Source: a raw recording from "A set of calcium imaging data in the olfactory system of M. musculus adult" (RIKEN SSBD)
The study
In vivo two-photon GCaMP imaging of sensory neurons, their axon terminals in glomeruli, and mitral/tufted cells, comparing activity during nasal airflow and during odors at several dilutions. This is one recording of many; a companion used the same odor with continuous airflow.

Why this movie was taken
It records mitral/tufted cells (dendrites in glomeruli, inferred) with valeraldehyde 1:10000 and periodic airflow, one artificial sniff per 0.6 s. Odor, dilution and airflow are inferred, partly from labels; the file name does not state the airflow. GCaMP variant unknown. Both panels show the same 509 x 24 µm strip, 0.66 µm per pixel. Top: fluorescence in gray, lightly smoothed. Bottom: dF/F against the mean of 41-46 s, 4 µm blur: black no change, red +30%, yellow +80%, white +150% or more, blue -25%, cyan -50%. Frames are 0.106 s apart, each the mean of 3 scans, from 41.0 to 60.8 s of a 315 s recording. Stimulus times were not recorded; the first of six odor presentations is inferred at about 48 s. No motion or bleaching correction, and detector offset is not subtracted, so brightness changes may include movement. The recording may be uneventful.

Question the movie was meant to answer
Does fluorescence change along the strip with the sniff cycle or around the inferred odor time, where, and in which direction?

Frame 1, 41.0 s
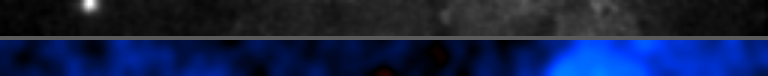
Mitral and tufted cells, the output neurons of the olfactory bulb, each send an apical dendrite into one glomerulus, where it branches into a tuft. There it receives glutamate from sensory axons that all carry the same odorant receptor, while periglomerular and short-axon cells shape that input. GCaMP reports the calcium that enters these dendrites when they depolarize and spike. In other work, moving air alone locks sensory neurons to the sniff rhythm, at least partly by mechanosensation (PMC7378796), so glomeruli may follow sniffing even without odor. This recording tests how dilute valeraldehyde adds to or reshapes that rhythm, with artificial sniffs probably every 0.6 s.

No odor is expected yet. Two adjoining regions of brighter neuropil probably hold the tufts of neighboring glomeruli, and the small, very bright spot far from them could be a strongly labeled cell body or process. One patch about 70 µm across, the size of a glomerulus, sits roughly 30% below its own 41-46 s mean. The dimmer tissue on its far flank is nearly 20% low, while the adjacent bright neuropil and the rest of the strip are only about 5-10% low. Tufts in that glomerulus are therefore probably at a calcium trough, perhaps between sniff-driven or spontaneous bursts, rather than inhibited by odor. Movement could contribute, but a dip centered on one glomerulus favors local activity; later frames must show whether it cycles.

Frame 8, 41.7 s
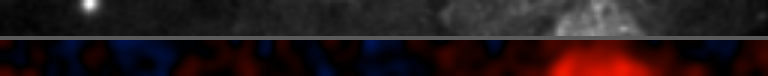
The tufts in this glomerulus go through one rapid calcium cycle before any odor is expected, which supports the earlier reading of a trough between bursts. Their signal jumps from the trough to above its mean within about 0.1 s, peaks near +30% at 41.2 s, drops below the mean by 41.4 s and to about -25% at 41.5 s, and rises again to over +20% at 41.7 s. The spacing of about 0.5-0.6 s fits the inferred artificial sniff. Probably each airflow pulse drives this glomerulus's sensory axons, whose glutamate depolarizes the tufts together; calcium then clears as input wanes and local inhibition acts.

The dimmer neuropil on the far flank lags by up to one frame, still low as the tufts rise and still slightly high as they fall. It may hold processes with a later sniff phase. The neighboring bright neuropil changes far less, so coupling differs between regions.

Fine structures brighten in place, arguing against sideways movement, but the fall is fast for GCaMP, so axial movement could contribute.

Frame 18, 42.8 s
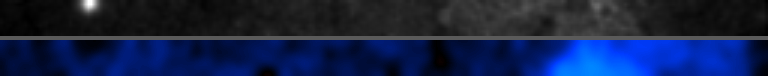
The glomerulus keeps cycling without odor, so its mitral/tufted tufts probably follow a standing rhythm rather than isolated spontaneous bursts. Their signal falls to about -30% at 42.2 s, recovers to about +25% at 42.4 s, then drops again to about -30% at 42.8 s. The two troughs are equally deep and about 0.6 s apart, one artificial sniff, so drive and clearance look alike from cycle to cycle.

The lag repeats: the flank is still low at 42.3 s, when the tufts are already recovering, and stays slightly high at 42.6 s as they return to their mean. Dim neuropil near the bright spot follows the flank's timing, so this later phase is not a local property of the flank, as I suggested. It may be diffuse sniff-locked activity, or breathing-related movement.

At 42.8 s the whole strip dims, but by about 30% in the glomerulus, 18% in the flank and 10% or less elsewhere. A uniform loss of focus would not grade it this way, and the bright spot stays in place, which favors calcium.

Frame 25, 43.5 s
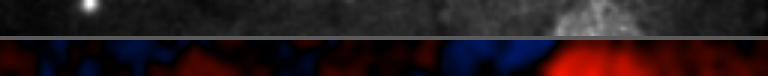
The tufts complete another cycle without odor, again at about the sniff interval: they are above their mean by 42.9 s, reach about +25% at 43.0 s, fall through their mean before 43.2 s to about -27% at 43.3 s, and jump again to over +20% at 43.5 s. Each airflow pulse probably recruits their sensory axons together, since this glomerulus leads the strip. At 42.9 s its core is already high while the flank is still low.

The surrounding tissue follows later. The flank catches up at 43.0 s, and the tissue near the bright spot peaks around 43.1 s, as the tufts decline. The neighboring bright neuropil shares this late phase, weakly high at 43.1 s and still low at 43.5 s. Out-of-focus dendrites or delayed network input could explain this, but so could pulsation of the brain.

The distant tissue declines gradually from 43.1 to 43.4 s, reaching its low after the tufts reach theirs. The strip is therefore not dimming all at once, as a sudden shift of the tissue would make it do.

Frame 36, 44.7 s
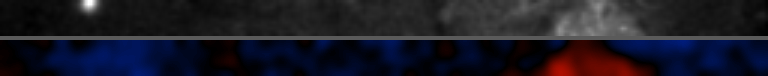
The glomerulus runs through two more cycles without odor. Its tufts peak near +25% at 43.6 and 44.2 s and bottom out near -30% at 44.0 and 44.6 s, then are rising again at 44.7 s. This spacing still fits one artificial sniff per 0.6 s, so each airflow pulse probably re-excites their sensory axons. In a companion recording with continuous airflow, this glomerulus shows almost no 0.6 s rhythm, which ties the rhythm to the airflow pulses rather than to spontaneous bursting.

The tufts again lead: at 44.7 s they are already high while the flank and distant tissue remain low. At 44.0 s the neighboring bright neuropil stays near its mean, and at 44.6 s it is only about 10% low, so the dips are not uniform dimming.

Bright puncta in the glomerulus fade in each trough but stay in the same place, as expected if they are tuft branches losing calcium. A small process at the strip's far end beyond the flank stands out in the troughs because its surroundings dim more than it does. Sideways displacement is therefore unlikely to cause the rhythm, although a small shift in depth cannot be excluded.

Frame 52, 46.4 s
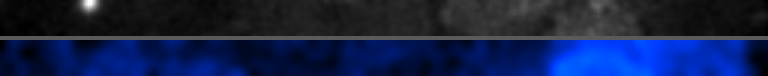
The glomerulus keeps following a rhythm without odor, and nothing yet suggests an added response. Its tufts run through three regular cycles, peaking near +25% at 44.8, 45.4 and 46.0 s and falling to about -30% at 45.1, 45.8 and 46.4 s. The even spacing of about 0.6 s matches one artificial sniff each time, so the sensory drive is probably steady.

The tufts still lead: they are low at 45.0 s while the flank is slightly high, and have recovered at 45.9 s while the flank is still low. This order fits airflow-driven sensory input reaching this glomerulus first, with a later, widespread component.

That component now clearly includes the neighboring bright neuropil, which exceeds the glomerulus at 45.6 s and dims weakly with the whole strip at 45.2 and 46.4 s. Diffuse dendritic activity is a likely source, since distant regions change by only about 10% while the tufts change by 50% or more.

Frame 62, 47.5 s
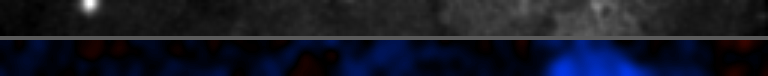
The glomerulus keeps its pre-odor rhythm, and nothing yet marks an odor response. Its tufts reach troughs near -28% at 46.4 and 46.9 s, with highs of about +24% at 46.6 and 47.1 s, and are falling again at 47.5 s. The 0.5-0.6 s spacing fits the inferred sniff, so airflow probably drives their sensory axons on each pulse. The swings match earlier ones in size, showing no build-up.

The tufts' lead is clear in the second cycle: they are high at 47.1 s while the flank has barely risen, the flank peaks at 47.2 s, and by 47.5 s the tufts are low while the flank is near its mean. Tissue near the bright spot also peaks late. The dim stretch between that tissue and the neighboring neuropil hardly brightens at either peak, so the later component is patchy.

An unlabeled gap in the glomerulus, perhaps a capillary or cell body, stands out more as the tufts around it brighten. Its place is unchanged, so this is contrast with active dendrites rather than movement.

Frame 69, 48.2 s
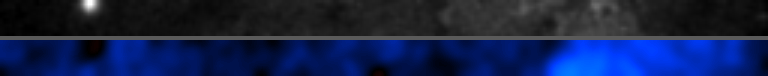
The glomerulus completes one more ordinary cycle across the inferred odor time, with no clear odor response yet. Its tufts pass from about -30% at 47.6 s through their mean at 47.7 s to roughly +28% at 47.8 s, then sink to about -28% by 48.2 s. The 0.6 s between troughs matches one artificial sniff, and the peak is no larger than before, so airflow alone could explain it. Odor may not have arrived, or this dilution may recruit too few sensory axons here.

The tufts rise over about 0.2 s and fall over 0.3-0.4 s, as expected if glutamate drives rapid calcium entry that then clears. They recover first, while the flank is still low at 47.7 s, and the flank and distant tissue outlast them at 48.0 s.

Puncta in the glomerulus appear at 47.7 s, before its average signal is high, so some tuft branches probably respond ahead of the rest. The strip-wide dimming at 48.2 s resembles every earlier trough and should not be read as odor-evoked inhibition.

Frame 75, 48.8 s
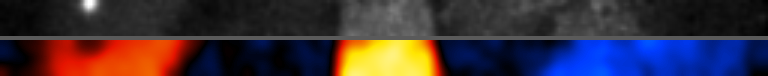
Two groups of mitral/tufted tufts respond abruptly, almost certainly to valeraldehyde. In the previously dim stretch beside the neighboring neuropil, fluorescence roughly doubles between 48.7 and 48.8 s across a sharply bounded patch about 60 µm wide. That is the size of one glomerulus, so odor-activated sensory axons probably release glutamate there together and depolarize the tufts sharing that input. The tissue around the bright spot rises about 40% in the same frame over a wider area, perhaps another, more weakly driven glomerulus.

Displacement cannot easily explain this: the neuropil bordering the patch keeps its structure and brightness. My reading of the tissue near the spot as carrying only diffuse activity or movement now looks incomplete.

The sniff-following glomerulus completes its usual cycle, near +20% at 48.4 s and about -28% at 48.7 s. It is still low at 48.8 s, so airflow-driven and odor-driven activity separate by glomerulus. Its trough matches earlier ones and is not evidence of odor-evoked inhibition.

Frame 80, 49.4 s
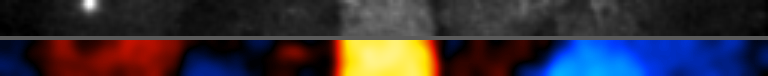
Odor drive peaks in both responding glomeruli and then partly subsides, as expected if one sniff delivers a pulse of valeraldehyde to their sensory axons. Tufts in the strongly driven glomerulus exceed +150% from 48.9 to 49.2 s, probably reaching about +190% at 49.0 s, then fall to about +100% by 49.4 s. Tissue around the bright spot peaks near +80% at 48.9-49.0 s and falls to below +20%. Its active area, about 80 µm wide with a distinct edge, now looks like a second, more weakly driven glomerulus. The strong tufts keep much of their calcium into the next sniff, so responses could summate.

The sniff-following glomerulus reaches only about +8% at 48.9 s, below every earlier peak (+21 to +29%), and then falls to about -34% at 49.4 s, slightly deeper than any earlier trough. Its flank still peaks at its usual size, so the weakening is confined to the glomerulus. Lateral inhibition recruited by the odor-driven glomeruli could blunt this cycle, but so could a weaker airflow pulse while odor is delivered, and one cycle cannot decide.

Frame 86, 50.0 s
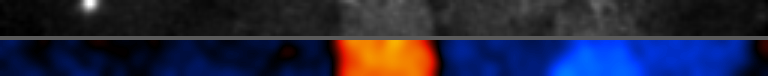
Valeraldehyde drives a second burst in both responding glomeruli, about one sniff after the first, so odor-evoked sensory input probably arrives in pulses. Airflow sniffs need not be what pulses it: in a companion recording with continuous airflow, the same two glomeruli also burst twice, about 0.7 s apart. Tufts in the strongly driven glomerulus jump from about +100% to beyond +150% at 49.5 s, when the weaker glomerulus is still below +20%. The weaker one follows at 49.6 s and averages about +45%. Both rose in the same frame in the first burst, so this order is not fixed.

The strong tufts peak as high as before, near +190%, and are declining along a similar course at 49.9 s, so they neither summate nor clearly adapt. The weaker glomerulus reaches only about half its first peak, which sensory adaptation, presynaptic inhibition or less odor could explain.

The sniff-following glomerulus again peaks low, about +13% at 49.6 s, and averages roughly 10% below normal across these two cycles. Two weak cycles coinciding with two odor bursts make an odor-linked decrease likely. In other work such inhalation-linked suppression exists but is uncommon in calcium signals (PMC6597857). Lateral inhibition is one possible cause; a weaker mechanical pulse during odor delivery is another.

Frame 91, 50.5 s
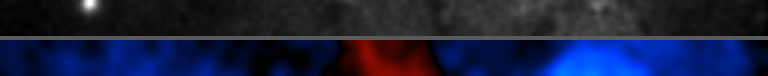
Odor drive to the tufts in the strongly driven glomerulus has lapsed, and their calcium now clears without a third burst. Their signal declines steadily from about +55% at 50.0 s to roughly +35% at 50.2 s and +10% at 50.5 s. The weaker glomerulus shows only the faint, strip-wide rise at 50.2 s.

A missed sniff is unlikely to explain this. The sniff-following glomerulus jumps from about -30% to above its mean at 50.1 s, reaches about +26% at 50.2 s, and is back near -28% by 50.5 s, so airflow probably still arrives. Valeraldehyde may have ended or thinned below threshold, or adaptation and presynaptic inhibition may have silenced its sensory input.

The strong tufts keep falling even as the rest of the strip brightens, so this is probably real calcium clearance. The sniff-following peak is back to ordinary size within one cycle of the last odor burst, so its weakening during odor left no lasting suppression.

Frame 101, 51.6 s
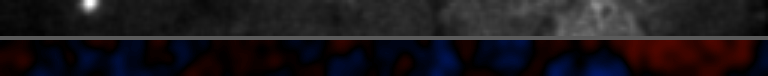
The odor-evoked calcium transient has ended, and the bulb is back to its airflow rhythm. Tufts in the strongly driven glomerulus sit within a few percent of their mean from 50.8 s, with no new burst or clear undershoot. The sniff-following glomerulus meanwhile completes two cycles, so airflow probably continues while valeraldehyde is gone, below threshold, or no longer effective after adaptation.

That glomerulus jumps from about -28% to +29% between 50.5 and 50.7 s, falls to about -30% at 51.2 s, and reaches roughly +28% at 51.4 s. These peaks equal the largest pre-odor ones, arguing against lasting lateral inhibition.

Its tufts still lead: their core recovers at 51.3 s while the flank and tissue near the bright spot are about 13% low. The weakly odor-driven glomerulus around the spot keeps its sniff rhythm, but every peak barely exceeds its old mean, and its average over whole cycles is about 5% low. That points to a mild undershoot after odor, through adaptation of its sensory axons, inhibition, or calcium extrusion in its tufts.

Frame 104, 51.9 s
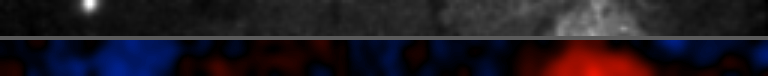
The sniff-following glomerulus runs into another airflow cycle, with no new odor burst. Its tufts slip from near their mean at 51.6 s to about -26% at 51.8 s, then jump to roughly +20% by 51.9 s, about one sniff after the previous rise. Such a steep rise, strongest in the glomerular core, fits synchronous glutamate release from its sensory axons.

The tufts lead as before: at 51.9 s the flank has only regained its mean, and the weakly odor-driven glomerulus near the bright spot is still about 10% low. Its late timing explains part of that dip, since it also lagged before odor, but its average over the cycle is still about 5% down, so a mild undershoot probably persists. Tufts in the glomerulus most strongly driven by the odor stay close to their mean.

The flank falls from about +6% to -20% within 0.2 s, the same swing it made on every sniff before odor, so its coupling to the rhythm is unchanged.

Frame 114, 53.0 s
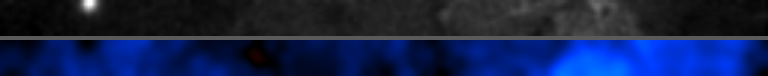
The sniff-following glomerulus keeps cycling with no sign of another odor burst, so its tufts are probably still driven by airflow alone. Their calcium signal peaks near +25% at 52.0 s, falls to about -28% at 52.3 s, regains about +29% by 52.5 s, then drops to about -28% at 53.0 s. Peaks and troughs 0.5-0.7 s apart fit one artificial sniff, and their undiminished size still argues against lasting lateral inhibition.

The tufts lead again: they have fallen below their mean at 52.2 s while the flank is near its own, and part of their core is recovering at 52.4 s while the flank is at its trough. The neighboring bright neuropil runs later still, weakly high at 52.8 s.

At 53.0 s almost the whole strip dims, including the glomerulus most strongly driven by the odor, which is about 7% low. This is the usual trough of the sniff cycle, seen equally before odor, and it is not good evidence of post-odor inhibition.

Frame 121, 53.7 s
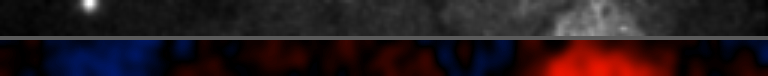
The sniff-following glomerulus completes another airflow cycle and begins the next, with no new odor burst. Its tufts jump from about -28% at 53.0 s to above their mean one frame later, reach about +27% at 53.2 s, fall to around -24% at 53.5-53.6 s, and return to about +24% at 53.7 s. This spacing still fits one artificial sniff, and the undiminished peaks again argue against lasting lateral inhibition.

The tufts lead at both rises: at 53.1 s their core has recovered while the flank is still low, and at 53.7 s the flank is only near its mean while tissue near the bright spot is slightly low. The most strongly odor-driven glomerulus stays slightly low at 53.2-53.3 s but is weakly high by 53.7 s, so this is not evidence of sustained inhibition.

The weakly odor-driven glomerulus now averages only about 2% below its earlier mean, so its undershoot is fading about 3-4 s after the last burst.

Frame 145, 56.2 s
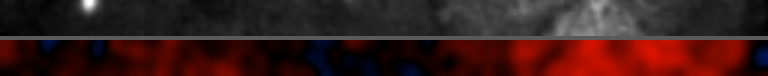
The sniff-following glomerulus keeps its airflow rhythm, with no sign of a renewed valeraldehyde response. Its tufts peak five times, at 53.8, 54.3, 55.0, 55.5 and 56.1 s, each near +30%, with troughs of about -24 to -29% between. Four intervals of 0.5-0.7 s fit four artificial sniffs, so the glomerulus probably answers every airflow pulse.

The tufts probably still receive sensory drive first. At 54.6 and 55.8 s they have fallen further than the flank, whereas at 55.4 s the two are equally low, as the tufts are about to recover.

The most strongly odor-driven glomerulus stays near or slightly below its mean, and tissue near the bright spot falls by about 10% only when most of the strip dims. Neither shows sustained inhibition. Puncta in the sniff-following glomerulus fade at 54.1 and 55.4 s and return at the peaks, as tuft branches would if they lose and regain calcium with the rest of the glomerulus.

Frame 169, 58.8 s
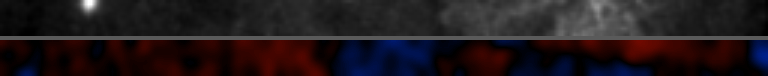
The sniff-following glomerulus continues its airflow rhythm about 10 s after the odor response began, with no renewed valeraldehyde burst. Its tufts peak at about +33% at 56.8 s, +25% at 57.4 s and +33% at 57.9 and 58.6 s, with troughs of -24 to -30% between. These swings are at least as large as before the odor, so any lateral inhibition has left no lasting mark here.

At 56.7 s the core is high while the flank and most other tissue are low, which fits sensory axons exciting these tufts first. By 58.8 s the core is back near its mean and the flank is weakly high.

The most strongly odor-driven glomerulus is about 5% low at 58.8 s, across roughly its full width, while tissue on either side is weakly high. It was as low just before the odor, at 47.4-48.1 s, so this probably reflects its weak coupling to the sniff rhythm rather than post-odor suppression.

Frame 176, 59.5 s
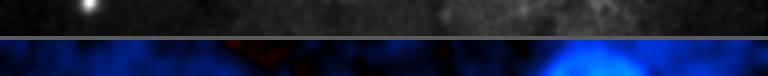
The sniff-following glomerulus completes one more airflow cycle, with no renewed valeraldehyde burst. Its tufts sink to about -22% at 58.9 s, are still low at 59.0 s, jump to roughly +27% by 59.1 s and fall to about -31% by 59.5 s. The 0.6 s between lows fits one artificial sniff, and the steep rise fits synchronous glutamate release from its sensory axons. Peak size is undiminished, so lateral inhibition has left no lasting mark here.

The tufts still lead: at 59.0 s they begin to recover as the flank reaches its low, and at 59.4 s they have fallen well below the flank.

Tufts in the most strongly odor-driven glomerulus return to about their mean at 59.3-59.4 s, so they are not held down after the odor. At 59.0 s a small process beyond the flank stands out because its surroundings dim more than it does, so it probably belongs to a cell outside the rhythm.

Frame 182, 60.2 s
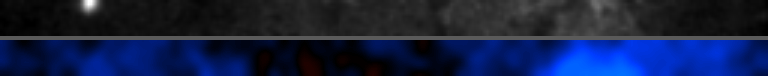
The sniff-following glomerulus completes another airflow cycle, with no renewed valeraldehyde burst. Its tufts climb from about -31% at 59.5 s through their mean to roughly +35% at 59.7 s, then decline over about 0.5 s to near -28% at 60.2 s. This fast rise and slower fall fit a synchronous pulse of sensory glutamate followed by calcium clearance, and the peak is slightly larger than any before odor.

The tufts lead again: their core recovers at 59.6 s while the flank is low, and the flank peaks one frame after them, at 59.8 s. Tissue near the bright spot stays high until 60.0 s.

The most strongly odor-driven glomerulus is near its mean at 59.8 s and about 5% low at 60.0 s while its surroundings are weakly high. It was as low just before odor, so this is better explained by weak coupling to the sniff rhythm or slow drift than by post-odor suppression. Puncta appear at 59.6 s before the glomerulus's average is high, so some tuft branches again respond first.

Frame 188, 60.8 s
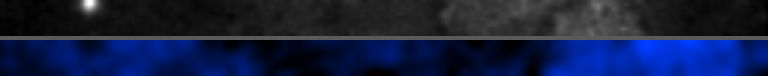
The sniff-following glomerulus completes a last airflow cycle with no renewed valeraldehyde burst. Its tufts jump from about -28% at 60.2 s to +16% one frame later and near +30% at 60.4 s, then fall to about -25% by 60.7 s, so airflow probably still triggers synchronous glutamate release from their sensory axons. They lead again: the flank is low at 60.3 s and high only at 60.4-60.5 s, while the neighboring bright neuropil stays high at 60.6 s, after the tufts have dropped below their mean. At 60.8 s the flank is the lowest region as the tufts begin to recover.

The most strongly odor-driven glomerulus is about 2-4% low at 60.5-60.6 s, while tissue on both sides is weakly high. It had the same offset in the last seconds before odor, so there is no good sign of lasting suppression; weak coupling to the sniff rhythm and slow drift are enough to explain it.

Overall, airflow and valeraldehyde probably drive different glomeruli, and the airflow-driven one weakened only while the odor-driven ones were bursting.

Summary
Mitral/tufted tufts collect glutamate from sensory axons within single glomeruli, and GCaMP reports the resulting calcium. From 41.0 s to the end, tufts in one glomerulus about 70 µm wide cycled every 0.6 s on average, from about -30% to +25-35%. The flank and distant tissue followed about 0.05-0.08 s later with smaller swings. Airflow probably drives this rhythm through the sensory axons: with continuous airflow, in the companion recording, it almost disappears. No rhythmic sideways movement is detectable here.

At 48.8 s a different, previously dim glomerulus about 60 µm wide roughly doubled in fluorescence within one frame, then exceeded +150% at 48.9-49.2 s. A region about 80 µm wide near the bright spot, probably a second glomerulus, reached about +80%. Both burst again at 49.5-49.6 s, about one sniff later. The strong response cleared to about +10% by 50.5 s, with no third burst. During the two bursts the sniff-following glomerulus peaked at only +8 and +13%, then regained its full rhythm by 50.2 s. The bright neuropil beside it showed no clear odor response.

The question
Answered for this one presentation, with limits. Around the inferred odor time, fluorescence rises strongly in one bounded glomerulus and moderately near the bright spot (48.8-50.0 s). No comparable burst appears before or after, and the companion recording shows the same two glomeruli responding at nearly the same time. Valeraldehyde is the likely cause, although stimulus times were not recorded.

Fluorescence also swings both ways at the inferred sniff period, most strongly in a third glomerulus: low at 41.0, 46.4 and 50.0 s, high at 53.7 s. The loss of this rhythm under continuous airflow supports sniff locking, but without an airflow trace the phase is unknown, and a small movement in depth cannot be excluded.

One decrease coincides with the odor: the sniff-following glomerulus averages about 10% low during the two bursts (48.9-49.9 s), with peaks below all 13 earlier ones (+21 to +29%). Its cause is open.

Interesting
1. The airflow-driven glomerulus weakened only while odor-driven glomeruli burst. Lateral inhibition could do this, but so could a weaker mechanical pulse during odor delivery; in the companion, under continuous airflow, the same glomerulus rises weakly (+12 and +15%) with the two bursts. I am confident of the reduction in this presentation, not of the cause. Compare all six presentations with odorless puffs from the same valve, record airflow, then block GABA receptors locally.

2. Odor drive made only two bursts, equally high in the strong glomerulus but about half as large the second time in the weaker one. Two bursts also occur with continuous airflow, so the odor delivery itself may be pulsed. A brief odor pulse, sensory adaptation or presynaptic inhibition could explain the ending. Record odor concentration at the nose and image sensory axon terminals.

3. After the bursts, the weakly driven glomerulus averaged about 5% below its earlier level for about 2 s (50.6-52.4 s) and recovered slowly; the companion shows a smaller dip. The strongly driven one showed no clear undershoot, and its late dips of about 5% match its level just before odor. Confidence in a true post-odor undershoot is moderate. Average all presentations with blank trials.

